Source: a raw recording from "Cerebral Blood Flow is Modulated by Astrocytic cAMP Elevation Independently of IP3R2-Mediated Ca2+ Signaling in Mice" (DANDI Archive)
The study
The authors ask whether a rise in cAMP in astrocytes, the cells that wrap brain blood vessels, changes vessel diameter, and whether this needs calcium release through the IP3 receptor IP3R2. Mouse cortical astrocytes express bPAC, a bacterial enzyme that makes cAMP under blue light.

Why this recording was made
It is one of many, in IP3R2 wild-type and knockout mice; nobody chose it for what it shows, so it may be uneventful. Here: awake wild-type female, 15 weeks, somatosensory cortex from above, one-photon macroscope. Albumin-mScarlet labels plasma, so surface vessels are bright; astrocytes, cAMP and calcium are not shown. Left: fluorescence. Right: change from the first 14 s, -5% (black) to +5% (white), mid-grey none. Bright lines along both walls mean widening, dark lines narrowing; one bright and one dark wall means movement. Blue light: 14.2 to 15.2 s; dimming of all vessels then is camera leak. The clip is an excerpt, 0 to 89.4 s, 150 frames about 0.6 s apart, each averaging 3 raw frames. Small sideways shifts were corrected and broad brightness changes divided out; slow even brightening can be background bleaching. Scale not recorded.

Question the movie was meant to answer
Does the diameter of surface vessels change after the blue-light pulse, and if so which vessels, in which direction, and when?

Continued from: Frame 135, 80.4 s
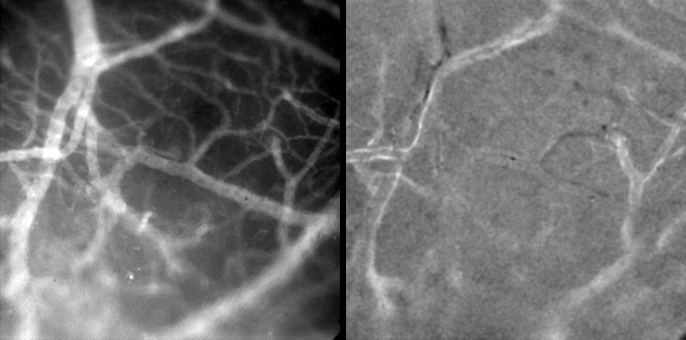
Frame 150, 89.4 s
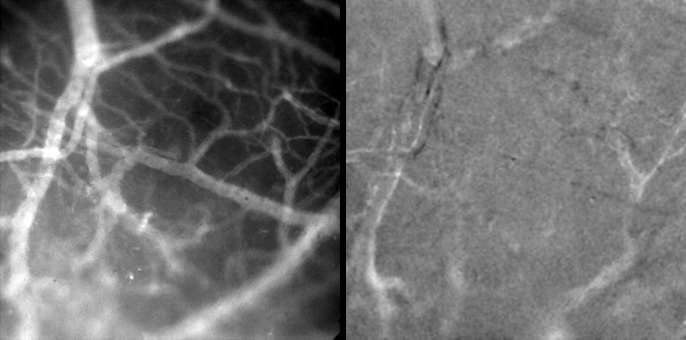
The presumed artery makes two more swings and ends still above its pre-light calibre. It peaks at 81.0 s, 11 to 15% wide, as smooth muscle relaxes, narrows to 2 to 4% below average at 82.2 to 82.8 s, and then relaxes again for almost 5 s, from 84.0 to 88.2 s, reaching 8 to 11%. At 89.4 s its walls are faintly bright on the entering segment and sideways branch, 2 to 3% wide, and dark beside the trunk. The fork keeps 4 to 5% of widening even at 82.8 s and about 6 to 7% at 89.4 s, so not every arterial segment returns fully.

The crossed vein is darkest around the crossing as the fork peaks, so compression probably plays a part; red-cell-rich flow probably contributes too.

Through 74 s after the light, no steady plateau appears, but the average calibre of artery and fork over the last 15 s is about 5 to 8% above the pre-light average, with the swings riding on top. The trunk does not widen, so a general blurring of vessels cannot explain it. A slow bPAC-driven relaxation, raised arousal or a slow spontaneous change all remain possible; one recording without a no-light control cannot decide.

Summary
Pial arteries set cortical blood supply through smooth muscle tone, and veins passively drain it. Astrocyte endfeet are placed to influence that tone, but only plasma is visible here. The presumed artery, which enters from the top edge, follows the trunk and leaves sideways, changed calibre repeatedly before any stimulus, within about 7% below and 5% above its average. After the light at 14.2 to 15.2 s it widened by 11 to 13% at 16.8 s, lost this by 18.0 s and was 6 to 8% narrow at 19.8 s. From about 22 s its swings rode on a raised level: dilations of 9 to 16% came at 24.0, 38.4, 47.4, 57.0, 64.2, 75.0, 81.0 and 87.6 s, separated by returns to baseline or up to 5% below it. Mean calibre was about 3% above the pre-light average between 30 and 45 s and 5 to 7% above in the last 15 s. The forked vessel rose and fell with the artery from the first frame, so it is probably an arterial branch, and the wide vessel probably carries an artery alongside a vein. The curved tributary and the vein it joins varied mainly with plasma and red-cell content.

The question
Yes, surface vessels change diameter after the light. The presumed artery and the forked vessel first widen from 15.6 to 17.4 s, to about twice or more their largest pre-light swing, return within 3 s and narrow. They then widen slowly on average while continuing to swing; the artery touches baseline even at 82.8 s. The veins show no active dilation: the upper trunk narrows slowly by about 2.5%, mostly at one edge.

The cause cannot be read from this recording. A second recording of the same mouse shows a similar raised and swinging artery, which is back near baseline in its last 15 s. Of two other wild-type mice, one shows no early widening and the other only a late rise of a few percent. In two knockout mice the best-resolved artery also dilates by 11 to 14% at 17.4 s and then shows no lasting rise. So the early dilation does not need IP3R2. The flash arousing the mouse, direct action of blue light on smooth muscle (PMC5290324), or IP3R2-independent bPAC signalling could explain it. The slow rise could depend on IP3R2, but so few recordings, without a no-light control, cannot show it.

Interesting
First, separate arterial segments dilate nearly together, in swings dominated by a rhythm of about 8 s, while the sideways branch and fork led by about one frame at 67.8 and 78.0 s. This could reflect shared arousal or relaxation conducted along the wall toward larger vessels, known for pial arteries in awake mice (PMC7481125). I am sure of the synchrony, unsure of the lead, which averages only about 0.1 s. Faster imaging with pupil, whisking and movement recording would test both.

Second, plasma-rich or red-cell-rich streams hug one edge of the receiving vein, bright at 20.4 s and dark at 61.8 s. Unmixed laminar flow is likely. The vein also tends to darken just past the crossing when the fork widens, so compression by the dilating artery may add, though red-cell content also varies. Labelled red cells and two-photon calibre measurements would separate them.

Third, the lower trunk's edge brightens steadily after the light whatever the artery does. Both edges there shift sideways by a similar small amount without widening, so slow movement of the tissue is likelier than dilation. Depth-resolved imaging with no-light controls would decide.

